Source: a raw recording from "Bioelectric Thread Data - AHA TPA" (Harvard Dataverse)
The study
The authors make fibrin threads seeded with human iPSC-derived cardiomyocytes (WTC-GCaMP6f line), meant to carry excitation between pieces of heart tissue. This collection was made as a proof of concept for delivering threads by suturing. One perfused healthy rat heart received three sutures in turn, so its repeated trials are not independent.

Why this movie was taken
It is a trial with suture 3 in the left ventricle, paced at 1 Hz. Left: raw fluorescence, grey (inferred green camera). Right: dF/F, 0-28.6%, square-root scale, black-purple-orange-pale yellow, against a running 4 s resting baseline, lightly smoothed and damped in dim areas. The channel mixes GCaMP6f calcium (human cells only) with a weak rat di-4-ANEPPS voltage signal (1-2%, brightening on depolarisation). The trigger records 16 pulses, first at 0.57 s, then every 1.000 s; a stimulus does not imply a response. Electrode site is not recorded (probably the suture), nor is any contraction blocker. 546 frames of 30 ms (averaged from 1 ms frames), 0-16.38 s, the whole recording; about 33 µm per pixel before 3x enlargement. Motion is uncorrected: edge or texture flicker can be movement, and glow beside tissue scattered light.

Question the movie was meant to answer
Does fluorescence change during pacing, where, and with what timing relative to the stimuli?

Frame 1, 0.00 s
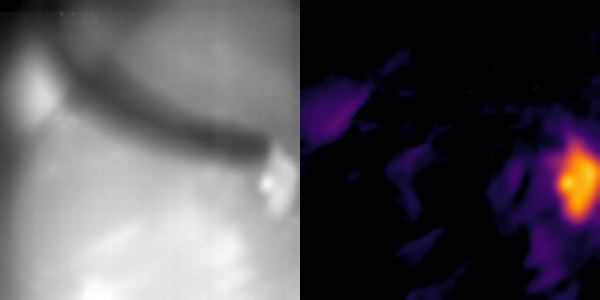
The system joins two excitable tissues: a perfused rat left ventricle and a fibrin suture seeded with human iPSC-derived cardiomyocytes. In such human cells, L-type calcium entry triggers sarcoplasmic reticulum release, and SERCA refills the store [PMC3069979]; GCaMP6f brightens as it binds that calcium, then dims as SERCA and sodium-calcium exchange clear it. The rat muscle contributes only di-4-ANEPPS, a 1-2% voltage signal that contraction can easily swamp. The trial asks whether 1 Hz stimuli drive calcium transients in the graft, and with what delay.

The graft is probably already in a calcium transient. A compact patch at the end of the dark curved band, also bright in raw fluorescence, stands roughly 15-20% above baseline, far more than the rat voltage dye should give, so it is likely exposed human cells on the suture. Because the first recorded pulse comes only at 0.57 s, that pulse cannot have caused this. The human cells may have fired spontaneously, been driven by the heart, or answered an earlier, unrecorded stimulus. A second bright patch, at the band's other end, shows only a faint change, which movement could produce, as could the streaks over the ventricle. The band stays silent; in a companion recording it lies elsewhere across the same ventricle, so it is a movable object, probably a lead or instrument, and not a groove.

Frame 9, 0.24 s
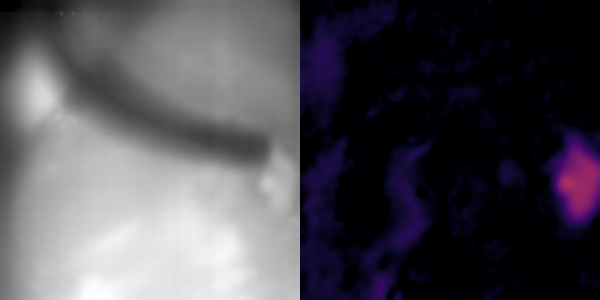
The human cells in the graft are clearing calcium, which strengthens the reading that a transient was already under way. The patch falls smoothly from roughly 15-20% above baseline to 3-5%, passing half its starting value near 0.13 s, and it dims in raw fluorescence while keeping its outline. Motion would more likely give paired bright and dark edges. SERCA and sodium-calcium exchange probably drive the fall, with GCaMP6f's own calcium release blurring its speed. The parts are not quite in step: cells near the band's end are ahead in the decay, at 15% against 20% on the outer side and in the small lobe facing the ventricle, so they probably fired several hundredths of a second earlier. No recorded pulse has occurred.

The rat ventricle brightens briefly near 0.06 s, probably a rat beat seen through di-4-ANEPPS, and the graft's decay runs through it without a step. Faint streaks beside the graft are largely gone by 0.15 s, while a curved streak farther away persists and the signal at the opposite bright patch shifts toward the heart's edge. This suggests the heart moving after that beat. What triggered the graft remains unknown.

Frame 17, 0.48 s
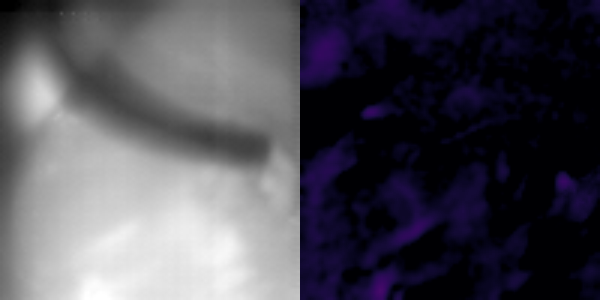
The rat ventricle probably fires on its own here, about 0.18 s before the first recorded pulse and about 0.33 s after the flash at 0.06 s. At 0.39 s the muscle on both sides of the band brightens for one frame, by about half a percent below the band and up to nearly 1% locally, and has mostly dimmed by 0.42 s. That brevity suits di-4-ANEPPS reporting a short rat action potential, averaged over 30 ms, with the front crossing too fast to follow. Lamp flicker is less likely because the bright patch at the band's far end does not brighten with the muscle, although movement could mask its change. Irregular streaks then return over the ventricle, as expected if contraction follows excitation.

The human cells keep clearing calcium, falling from 3–5% to less than 1% above baseline, with the small lobe facing the ventricle lingering longest. They show no new transient within 90 ms of the ventricular flash. The graft may be poorly coupled to the heart or, given the long action potentials of human cardiomyocytes, still refractory. One beat cannot separate these.

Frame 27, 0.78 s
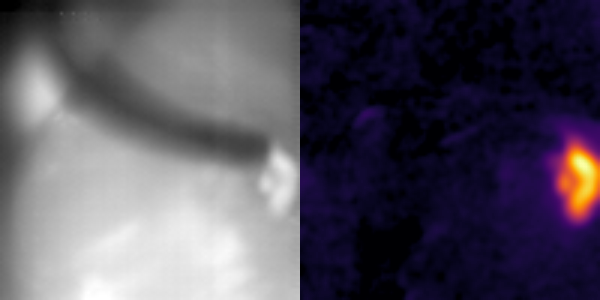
The human cells fire a new calcium transient that is probably captured by the first recorded pulse. The graft is quiet when the pulse arrives at 0.57 s, and by 0.63 s a small focus near the band's end has risen by about 4%. The ventricle next flashes only at 0.72 s, so that beat cannot have started it, though a spontaneous graft beat, or slow conduction from the flash at 0.39 s, remains possible.

Calcium rises along the graft's outer side by 0.69 s. By 0.78 s the focus and outer side are near 24%, while the small lobe facing the ventricle, silent until about 0.70 s, is only half filled at 12%. Half-rise comes about 0.11 s after the pulse at the focus, 0.145 s midway along the outer side, 0.17 s at its far end and 0.21 s in the lobe. Covering roughly half a millimetre in 60 ms means about 1 cm/s, slow even for human grafts, which in guinea pig hearts conducted below 10 cm/s [PMC7523067]. Patchily coupled cells are the likely reason. The lobe is also where calcium lingered longest at 0.48 s, as expected of the last part to fire.

The ventricular flash, about half a percent and mostly gone by 0.78 s, comes 0.33 s after the last one. That fits an intrinsic rat rhythm near 180 beats/min, but one beat cannot exclude graft-to-heart conduction.

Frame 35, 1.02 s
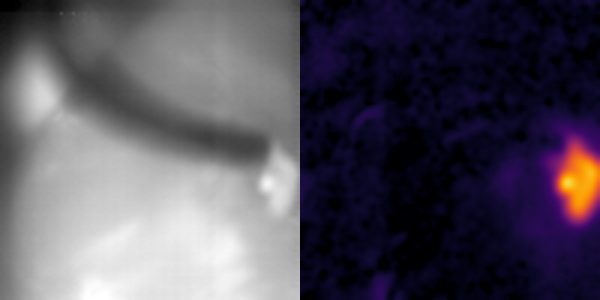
The graft passes from release-dominated to clearance-dominated calcium handling, and its parts do so in sequence. The focus near the band's end peaks first, at about 26% near 0.84 s; the outer side follows at about 28% near 0.87 s and falls to about 19% by 1.02 s. The small lobe facing the ventricle, only half filled at 0.78 s, keeps rising until about 0.93 s and is still at roughly 20%, now level with the outer side and above the focus. Late activation through weakly coupled cells is the likely cause, since the lobe then decays about as fast as the rest.

The decay now closely resembles the one under way at 0.00 s, about one second earlier. That suggests a graft rhythm near 1 Hz, as expected if pacing began before recording, but a spontaneous rhythm could match.

The ventricle shows no clear new flash; an intrinsic 0.33 s rhythm predicts the next near 1.05 s. Faint signal immediately beside the graft waxes and wanes with it, so it is probably scattered graft light, although buried human cells could contribute.

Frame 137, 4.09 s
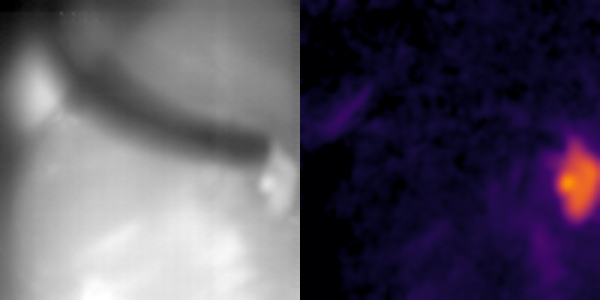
The human cells remain locked to the pacing, which now makes stimulus capture the best explanation. Just after the 3.57 s pulse the graft is quiet. By 3.70 s calcium has risen 10–14% near the band's end and down the outer side, while the ventricle-facing lobe is still silent. The outer side reaches about 27% by 3.85 s and falls to roughly half that by 4.09 s, with the lobe again lagging. The first rise comes 66–67 ms after each of the 1.57, 2.57 and 3.57 s pulses, so a spontaneous rhythm would need to match 1 Hz and its phase to within milliseconds. The repeated late lobe, less than half a millimetre away, supports a fixed, weakly coupled path, and the similar peak argues against calcium-store depletion.

The rat ventricle meanwhile keeps its own faster beat. It flashes nine times between 1.05 and 3.76 s, every 0.33–0.35 s, or nearly three times per graft cycle, and the faint brightening at 3.46 s is the tail of one of these. Three rat cycles slightly exceed one second: the flash that fell 0.16 s after the first pulse falls 0.19 s after the fourth. The graft does not share this slip. Streaks come and go with the rat beats, as contraction would produce.

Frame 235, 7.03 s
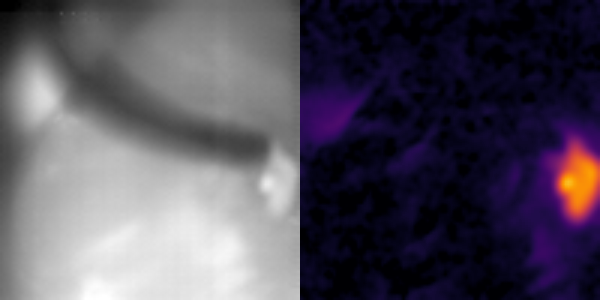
The human cells still follow the stimuli one-for-one, with no sign of fatigue or a changed route. Calcium is at baseline by 6.52 s. A focus near the band's end reaches roughly 4% by 6.64 s, starting about 65 ms after the 6.57 s pulse. By 6.79 s the focus and outer side are near 23–24%, while the ventricle-facing lobe is only about half as high; by 6.91 s the outer side is near 27% and the lobe has nearly caught up. The graft looks brighter now than at 4.09 s mainly because it is earlier in its decay, and it nearly matches 6.01 s. Refilling of stores and clearance are therefore probably steady.

The ventricle beats on every 0.32–0.35 s, with nine flashes in this interval, including 6.13, 6.45 and 6.79 s. No pulse falls on a flash. The beat that followed the first pulse by 0.16 s now follows its pulse by 0.22 s, a slow slip that the graft, still starting 66–67 ms after each pulse, does not share. This favours an independent rat rhythm. The graft's decay continues smoothly through the flash at 6.13 s, but refractoriness could hide coupling there.

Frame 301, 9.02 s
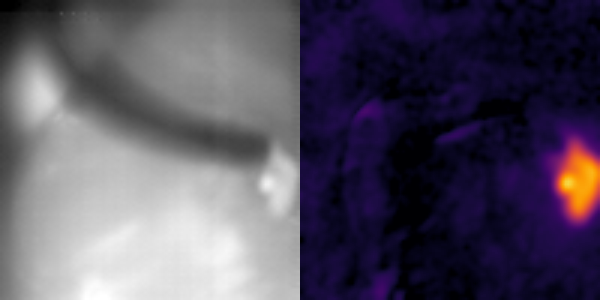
The human cells remain captured by the 1 Hz pulses, firing at the same site and spreading calcium along the same route. Calcium in the graft falls to about 1–2% by 8.39 s and lingers only in the ventricle-facing lobe at 8.51 s. About 65 ms after the 8.57 s pulse, the focus near the band's end rises. The outer side is bright by 8.78 s while the lobe lags, and at 9.02 s the lobe is outlasting the rest, much as at 7.03 s. Calcium release and clearance therefore still balance from beat to beat.

The ventricle flashes six times here, every 0.33–0.35 s, including one at 8.48–8.51 s, about 0.1 s before the pulse, and one near 8.82 s, after the graft has started. These are successive beats of one rhythm. The rat beat following each pulse has slipped from 0.16 s after the first pulse to 0.24 s now, while the graft's delay has changed by no more than about 5 ms. That favours stimulus capture over heart-to-graft conduction. The rat beat just before the 8.57 s pulse also brings no graft rise, although calcium there has almost reached baseline.

The streak along the band persists from 8.39 to 9.02 s, longer than one rat beat, so it probably reflects slower displacement of the heart or band, whereas the brief streaks follow the beats.

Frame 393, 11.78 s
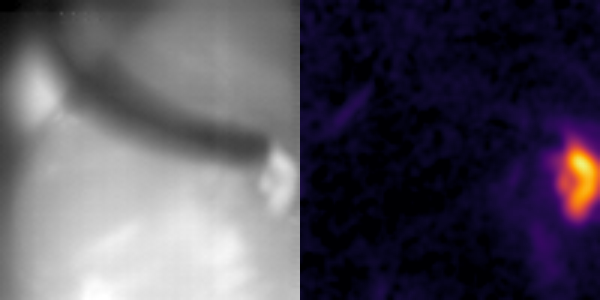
The human cells still answer each pulse, with no sign of failing capture or calcium-store depletion. The graft looks different from 9.02 s because it is earlier in its beat; at the matched stage, 11.00 s, it has much the same strength and pattern. From a peak near 27% at 10.88 s, calcium falls to roughly 9% by 11.15 s and near baseline by 11.54 s, so clearance is nearly complete before the next stimulus. After the 11.57 s pulse, the same focus near the band's end is active by 11.66 s. By 11.78 s calcium fills the outer side while the ventricle-facing lobe again lags, consistent with a stable, weakly coupled path.

The ventricle fires steadily every 0.33 s. The flash at 11.15 s is typical: its muscle brightens broadly by about half a percent as graft light falls, so graft scatter cannot explain it, and it is gone by 11.27 s. Three rat cycles now almost equal one second, so flashes fall about 0.24, 0.57 and 0.90 s after every pulse with hardly any slip. This stretch alone therefore cannot separate pacing of the graft from conduction of every third rat beat. The graft's smooth decay through the 11.15 s flash shows no extra beat, though refractoriness could still hide coupling.

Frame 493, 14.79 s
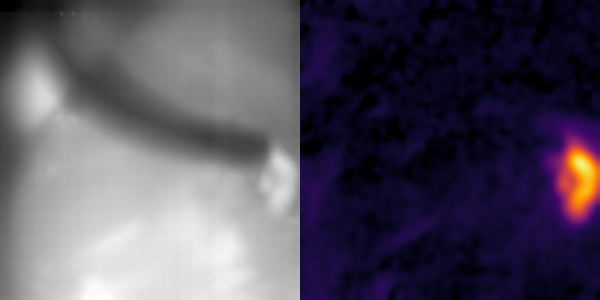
The rat ventricle probably throws a premature beat, and the human cells ignore it. After a regular flash at 12.17 s the muscle flashes again 0.09 s later, with the same broad pattern, then pauses 0.44 s before resuming its 0.33 s rhythm. Such an interval is possible in rat ventricle, whose refractory period in isolated hearts is near 35 ms [PMC4848716]. The regular flashes, which had come 0.10 s before and 0.24 s after each pulse, now come about 0.22 s before and 0.11 s after. Had every third rat beat been driving the graft, its firing should have moved by about 0.12 s. Instead the focus near the band's end still starts 66 ms after the 12.57 s pulse and again after the next two. The beats are therefore tied to the stimulus and not to the heart. The premature beat also leaves no mark on the graft's decay, though refractoriness could contribute.

The calcium cycle is essentially unchanged: the outer side fills first and the ventricle-facing lobe lags. After the 13.57 s pulse calcium peaks near 27% at 13.89 s, then halves about every 0.11 s, reaching 1–2% by 14.40 s, probably through SERCA and sodium-calcium exchange.

A streak of ventricle beside the graft is strong at 14.01 and 14.67 s, just before flashes, but weak at 13.89 and 14.79 s, when the graft is bright. It is mainly rat motion and voltage, with little graft scatter.

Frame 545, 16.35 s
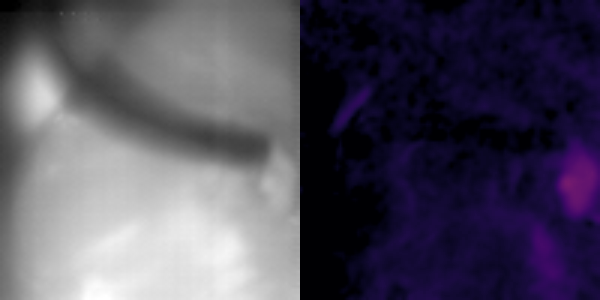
The human cells answer the last recorded pulse as before and are nearly back at rest as the recording ends. The graft is at baseline at the 15.57 s pulse. By 15.72 s the focus near the band's end reaches about 15% and the outer side about 10% with the ventricle-facing lobe silent; by 15.84 s they are near 25% as the lobe follows. Calcium falls to about 12% by 16.11 s and about 2% by 16.35 s, nearly matching 15.33 s, so clearance has not slowed. Peaks are about 5% smaller than in the first recorded beat, and somewhat more in the lobe, while resting fluorescence has fallen 4–5%; bleaching could explain much of this, but slight fatigue cannot be excluded. No long post-pacing interval was recorded to show whether the graft also beats alone.

The ventricle flashes at 15.36, 15.69–15.72, 16.05 and 16.35 s, the beats 0.33 s apart, and the streak beside the graft strengthens around each. The broad brightening at 15.72 s fades while the graft grows brighter, so it is not graft scatter. The rat beats keep the timing set after the premature beat, about 0.11 s after the pulse, and the graft starts 65 ms after it as before. This supports capture by the stimulus and argues against conduction of every third rat beat.

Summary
A fibrin suture carrying human cardiomyocytes sits on a beating rat left ventricle, and the two tissues run different cycles. The human cells, visible as a compact patch beside the end of the dark band, were already clearing calcium when recording began. From the first recorded pulse (0.57 s), they fired once after each of the 16 pulses. Each transient becomes visible 65–70 ms after its pulse at a focus near the band's end, then runs down the outer side at roughly 1 cm/s. The ventricle-facing lobe fills last. Calcium peaks 22–28% above baseline, depending on the part, 0.25–0.35 s after the pulse. It then halves about every 0.11 s, nearly reaching rest before the next pulse, probably through SERCA and sodium-calcium exchange. Route and timing hold through 16.35 s. Peaks shrink only 5–10%, which bleaching could largely explain.

The rat muscle brightens about half a percent, up to 1% locally, for a frame or two, about every 0.33 s. This is probably its own action potential. One premature beat (12.26 s) shifts its timing by about 0.12 s, and the graft does not follow. No conduction between graft and heart is demonstrated.

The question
The movie answers this clearly. Fluorescence changes strongly in the human cells of the exposed graft, with 16 transients 1.00 s apart and onset delays within about 5 ms of each other. The quiet graft at 3.57 s and its focal onset at 3.70 s show the order. Rat beats first slip against the pulses and then jump after the premature beat, while the graft stays fixed, so conduction of every third rat beat is very unlikely. A spontaneous 1 Hz rhythm locked this tightly is also unlikely, and a repeat 1 Hz recording shows the same delay. The ventricle shows no response to the pulses: no flash falls within 0.09 s of one. In a companion 0.5 Hz trial, with the band placed differently, the ventricle flashed within about 30 ms of every pulse, which is what direct capture of the heart looks like. Stimulus capture confined to the graft is therefore the best reading.

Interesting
The ventricle-facing lobe fires about 0.06 s after the middle of the outer side and 0.10 s after the focus in every beat, though only about 0.3 mm from the focus. Sparse gap junctions or a winding cell path could cause this. The delay is well supported, the cause is not. Activation maps from the 1 ms frames, followed by connexin-43 staining, could test it.

The premature rat beat is a natural test of coupling. It and dozens of ordinary rat beats leave no mark on the graft, including beats about 0.1 s before a pulse, when graft calcium is almost at rest. I am fairly confident the heart does not drive the graft; the reverse direction is less certain. Pacing at 0.8 and 1.3 Hz with an ECG, then stopping, would settle it.

The bright patch at the band's far end never shows a graft-like transient, only small changes in step with the rat beat, probably movement. It may lack living human cells, contain uncoupled ones, or not be suture at all. I am confident of the silence, not its cause. Local stimulation and human-specific staining could tell.

